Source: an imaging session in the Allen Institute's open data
# The cells that fire when the pictures stop

For an hour a mouse watched eight photographs that it knew well, flashed over and over. Then the screen went plain grey. The mouse did not move and its pupil hardly changed. Yet within four seconds, a handful of neurons that had been mostly quiet began to fire in long volleys. In the anterolateral visual area, the next 45 seconds of blank screen brought three and a half times the activity that the pictures had brought at rest.

Much of this session points the same way. Familiar pictures drive a few cells hard and appear to hold others down. A single missing flash seems to free some of the held cells, and the end of the stream others. How much the pictures can drive depends on a cell's depth, on whether the mouse is running, and on how recently it began to run.

## The circuit and the experiment

The cells are excitatory neurons in the upper layers of four visual areas of one adult male mouse. The primary visual cortex (V1) supplied 318 of them. Three areas that it feeds supplied the rest: the lateromedial (LM, 257), anterolateral (AL, 189) and anteromedial (AM, 69). All 833 were imaged together, about 11 times a second, at depths of 175 and 275 µm (AL at 175 µm only). Each area was sampled at one small site, so differences between areas may partly reflect which part of the screen each site saw.

The cells made the calcium indicator GCaMP6f, which brightens when they fire. A "transient" here is a brightening that stands well clear of the noise and probably marks a burst of spikes. Rates are transients per cell per minute, and they miss most single spikes.

The mouse had been trained to lick for water when a repeating picture changed, and had seen these pictures in 13 earlier sessions. This was its first passive session, with the spout withdrawn. Each picture appeared for a quarter of a second, followed by half a second of grey. The picture changed 347 times, and 185 flashes were left out, something the mouse had met in only one earlier session. Five minutes of grey came before and after, and a 30-second film played ten times at the end.

## A hidden population wakes after the last picture

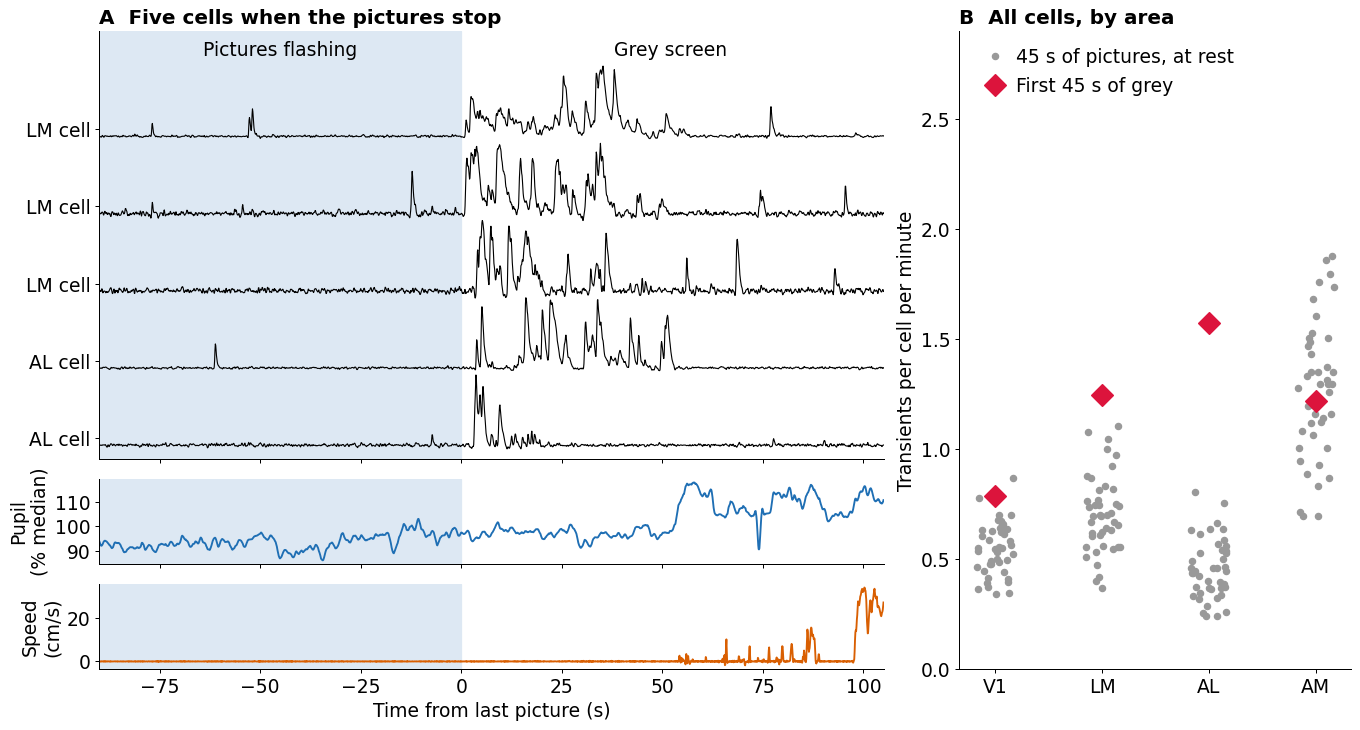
*A: the five cells with the largest increases, each scaled to its own peak. B: the first 45 seconds of grey against 43 equally long stretches of pictures, all with the mouse still.*

When the pictures ended, the population rate rose from 0.64 to 1.14, higher than in any of 43 resting stretches of the picture hour. It rose 3.5-fold in AL and 1.8-fold in LM. V1's 1.4-fold rise stayed within the range of ordinary stretches, and AM did not change.

A small minority made the difference. Fifty-two cells (6%) more than doubled the highest activity they had reached in any of those stretches. A typical stretch of pictures produced about two such cells, and a stretch of the settled grey screen before the pictures about 15. The 52 "after-cells" went from 0.4 to 8.7 transients a minute. They made up 11% of AL, 6% of LM and 4% of V1. Five of them supplied about a quarter of the added transients and, because theirs were so large, over half of the added signal. They started 1.0 to 3.8 seconds after the last picture. Some faded within about 20 seconds. Others were still firing when the mouse stirred, after about 53 seconds, so their natural duration is unknown.

The wheel and the eye were still during the volleys, and the pupil was within 2% of its usual resting size. The five leading cell bodies brightened by 39–125% on average, while the surrounding mesh of axons and dendrites, the neuropil, brightened by only 2–7%. Nor were the cells replaying the pictures. Only four of the 52 had a clear picture preference, cells with such preferences gave fewer transients than before, and the volleys did not keep the rhythm of the flashes.

The stream ended only once, but the opening grey period offers an independent check. Once it had settled, the after-cells fired about one transient a minute, against 0.4 for other cells that were equally quiet during pictures. So these cells favour a blank screen anyway. After the picture hour they overshot that rate roughly eightfold, a figure somewhat inflated because they were chosen for their peak.

Other work shows that the upper layers of V1 hold many excitatory cells that prefer low contrast (Millman and colleagues, eLife, 2020). My guess is that each flash inhibits cells of this kind, that they grow more excitable under prolonged inhibition, and that they rebound when it lifts. A slow afterimage arriving from earlier in the visual pathway could also drive them.

## A missing flash lets a ramp run on

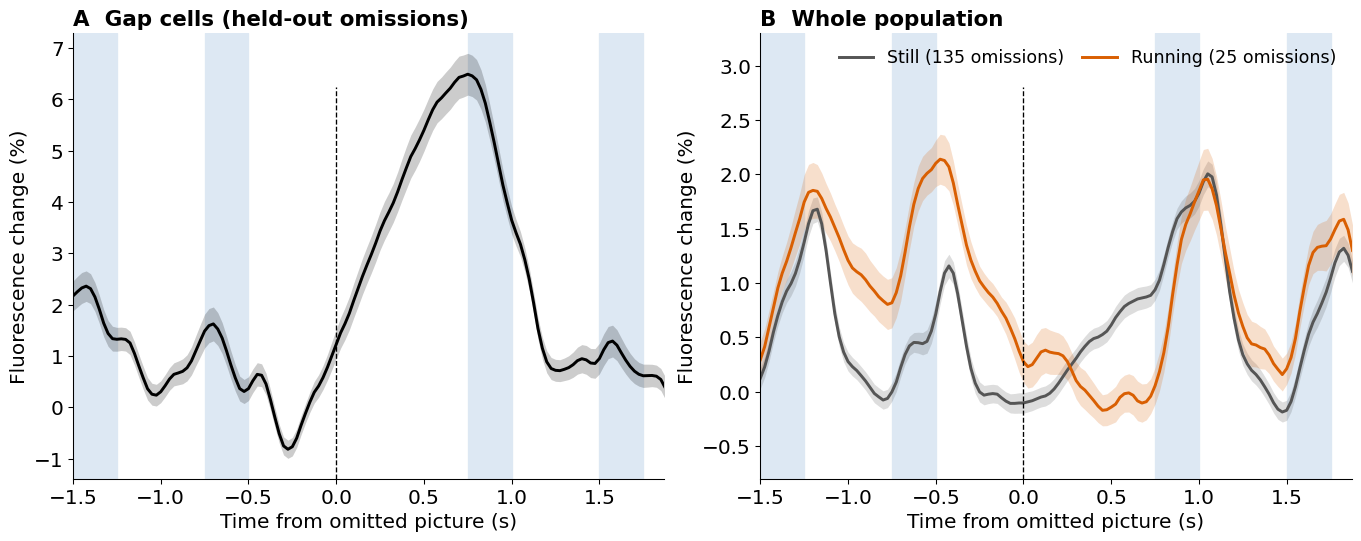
*Blue bands are pictures, and the dashed line marks when the missing one was due. Cells in A were chosen on one half of the omissions and are shown on the other. Shading is the standard error.*

Sixty-three cells (8%) were reliably more active at the end of an omission than at the end of an ordinary gap. The same comparison between two ordinary gaps picked out none. At the common depth of 175 µm, these "gap cells" made up 2% of V1, 7% of LM and 13% of AL. Deeper V1 held more, about 6%.

Their timing argues against surprise. They began to climb a quarter of a second before the picture was due, when nothing unusual had yet happened. Their fluorescence passed through the expected moment without a kink, at 1.2% above baseline, and reached 6.5% by the next picture. That picture removed nearly all of it within half a second. The simplest account is that every flash resets these cells and every gap lets them recover.

Electrical recordings in the same task also show uninterrupted ramps in visual cortex (Nitzan and Buzsáki, Science Advances, 2025). Imaging has found such ramps to be common in VIP interneurons, which inhibit other inhibitory cells, and rare in excitatory cells (Garrett and colleagues, eLife, 2020). The gap cells may be the excitatory cells that those interneurons release, although no interneurons were recorded here.

The population's response to an omission depended on behaviour. In the still mouse, mean fluorescence rose by 0.9 percentage points, and transients more than doubled, from 0.40 in the lull at the end of an ordinary gap to 0.91 at the end of the omission. In the running mouse, fluorescence fell by 0.8 points as the preceding response drained away, and transients stayed level, at 0.95 and 0.99, although the gap cells as a group still ramped.

Gap cells and after-cells are both most common in AL, but they are largely different cells. Only six belonged to both groups, where chance would give four. After-cells did rise slightly more than other cells during omissions. Release from the pictures therefore seems to have at least two speeds, one under a second and one of several seconds.

## Running amplifies vision, most of all after a rest

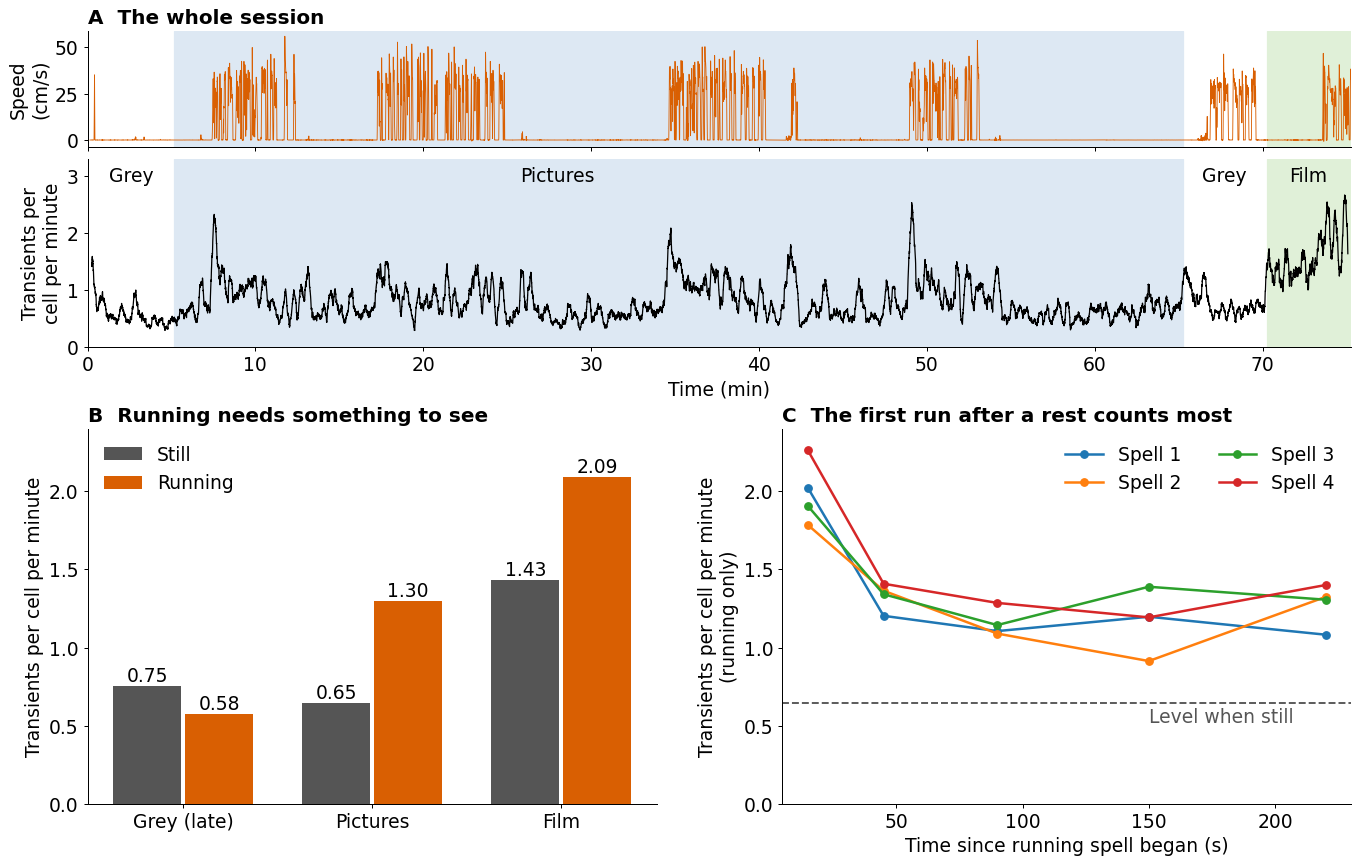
*A: running speed and population activity across the session; the peak at the very start is largely an artefact of the recording's edge. B: rates by screen content and behaviour. C: the four long running spells of the picture hour.*

This mouse alternated long rests with spells of stop-and-go running that lasted four to eight minutes. It ran for 21% of the picture hour, at about 28 cm/s. Running doubled the rate, from 0.65 to 1.30. It excited 37% of cells and suppressed 10%. The population also became more informative: its response to a single flash identified the picture 98% of the time during running and 83% at rest, on flashes not used to learn the code. Arousal, as the pupil reports it, explains little of the rise. At similar pupil sizes the rate was 1.16 when running and 0.68 when still.

On the grey screen the same running added nothing overall. The rate was 0.58, against 0.75 in the adjacent still periods. This rests on only two minutes of running, but no equal amount of running with pictures fell below 1.06. It agrees with the omissions, in which the running and resting rates converged once a picture failed to arrive. It also agrees with the finding that V1 excitatory cells respond to locomotion during visual stimulation but hardly in darkness (Pakan and colleagues, eLife, 2016). Running seems to multiply visual input.

Less expected, the multiplier partly wore off. In the first 30 seconds of a spell, after five to ten minutes of rest, cells fired at 1.95 during running. Beyond the first minute they fired at 1.16, although the mouse ran as fast or faster and its pupil stayed about as wide. All four spells of the picture hour showed this decline, so the effect renewed itself with each long rest. Pauses of a few seconds did not renew it. About three-fifths of the early excess remained after allowing for speed, pupil, gaze, eye and brain movement, the picture shown and the start of each individual run. The one spell on grey and the one during the film showed no such decline.

Noradrenaline axons in cortex are known to accompany rapid pupil dilations, and acetylcholine axons to stay active through locomotion (Reimer and colleagues, Nature Communications, 2016). A brief surge of the first on a plateau of the second would give this shape. So would cells that adapt to a steady modulatory signal, or a shift of gaze that moves the pictures onto cells not yet adapted to them. All three are guesses.

## Deeper cells in V1 and LM favour a change of picture

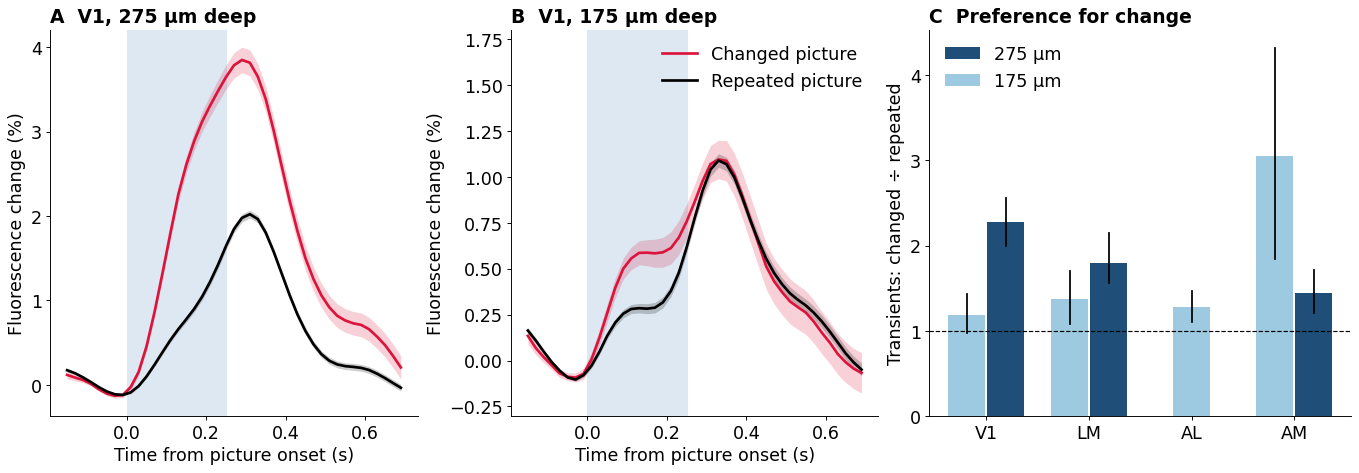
*A and B: mean V1 responses at two depths, on different vertical scales. C: transients after a changed picture relative to a repeated one, with 95% intervals across cells.*

A changed picture earned this mouse nothing, but its cortex still marked it. In V1, cells at 275 µm gave 2.3 times as many transients to a change as to a repeat. Cells just 100 µm above them gave 1.2 times as many, which is not distinguishable from no preference. LM showed a smaller step, 1.8 against 1.4, and upper AL gave 1.3. With V1 and LM pooled, the deeper cells led for all eight pictures, at rest and in running, and among both quiet and busy cells.

The advantage lasted about one flash. In the deeper planes, 1.8% of cells gave a transient to the first showing, 1.0% to the second and 0.9% to later ones.

Upper V1 was not blind to change. Its response had two parts. A small early part, while the picture was on, was 1.9 times larger for a change. A larger late part peaked about 80 ms after the picture vanished and was almost identical for changes and repeats. My guess is that picture onset arrives through synapses that weaken with use, and that this input dominates the deeper cells, which lie nearer the thalamic input layer. The upper cells add a late response, perhaps to the picture's disappearance, that does not tire from one flash to the next.

Depth is not a universal rule. Neuropil in upper V1 nearly doubled its response to a change, so the signal is present around cells that make little use of it. AM reversed the order, with 3.0 above and 1.4 below, though its upper plane held only 17 cells.

## Forty cells nearly suffice for the pictures, and the film recruits others

In the still mouse the pictures raised the overall rate only modestly, from 0.50 on the settled grey screen to 0.65. The mean brightening to a flash at rest shrank by about half over the hour, through habituation or optical drift. The median cell gave one transient every two and a half minutes. Although 64% of cells had some detectable preference among the pictures, picture identity explained more than 2% of response variance in only 151, and more than 10% in only 40. Twenty-one of those 40 lay in the deeper plane of LM.

That small group was nearly enough, but it did not hold the only copy. All cells together identified the picture on 86% of flashes, where chance is 12.5%. The best 40 reached about 80%, and all the others without them about 60%. Even the 682 weakly tuned or untuned cells reached 37%.

The quiet cells were not poor visual cells. The film raised the resting rate to 1.43, with a smaller pupil than during the pictures, and 63% of cells followed it repeatably. The 150 cells that gave six or fewer transients in the whole picture hour fired at 0.05 then and at 0.3 on grey. In the film they rose to 1.50, almost matching the 1.61 of all other cells. Ninety-eight of them locked to the film. How well a cell distinguished the pictures said nothing about how reliably it followed the film (rank correlation 0.04).

Familiar pictures are known to evoke less activity than new ones in this task (Garrett and colleagues, 2020), and learning may have thinned the code here. But the film also moves and contains many more scenes, so narrow tuning alone could explain the contrast. Cells that never fired could not be detected, which also favours finding quiet cells that fire at some other time.

## Blank-screen activity bears little trace of the pictures

On the opening grey screen, the summed activity of V1, LM and AL rose and fell together, with correlations of 0.48 to 0.59 between planes. AM followed more loosely, at 0.10 to 0.32, partly perhaps because fewer cells were sampled there.

Beneath this shared fluctuation, cells that liked the same pictures were barely more likely to fire together on grey than other pairs. Within an area, the correlation between tuning similarity and spontaneous coupling was 0.02 to 0.03 before the picture hour and about 0.05 after it. The later value is just above chance, and owes something to close neighbours. Between areas it was about 0.01. Similar film responses predicted coupling only slightly better, at about 0.08, so the learned pictures had no special standing. Spontaneous activity thus looks mostly like a broad change in excitability. Ten minutes of such sparse firing could, however, hide weak assemblies.

In all, 108 cells (13%) showed no picture preference, no repeatable film response and no omission response. The number falls to 41 if any faint flash-locked ripple counts as a response. The 108 were alive but sparing, with a median of 15 transients in the session against 42 for the others. Thirty-three of them became more active with running, and five were after-cells. The rest may be tuned to things never shown.

## Three cells that go quiet when the mouse runs

One deep AM neuron fired large bursts, with raw fluorescence reaching 5.7 times its resting level. It favoured one picture, but was on average more active on the opening grey screen than in the picture hour. Running cut its activity to about one-seventh. It was also quiet on the closing grey screen and almost silent in the film, even in the still mouse, so rest alone was not enough to drive it. Two small profiles 100 µm above it flashed with its bursts and fell to half in 0.2 seconds, against 0.5 seconds for the cell body. They are probably its own dendrites, reporting spikes that travel up from the cell body.

Two cells in upper V1 looked more absolute. Both answered the same picture with brightenings of about 30% during the long rests, and with essentially nothing during running or the pauses between runs. But they were following the eye, which held a different vertical position throughout the running spells. Even within the long rests, the two cells brightened by about 90% when the eye was furthest from its running position, and by only 4% when it was nearest. A shift of gaze probably moved their preferred feature out of the small patch of screen that each one sees.

Running, in other words, can change which cells carry a picture simply by moving the eye, as well as changing how strongly they fire. In this one mouse, resting, running, the film and the sudden absence of pictures each brought out cells that were much quieter at other times.

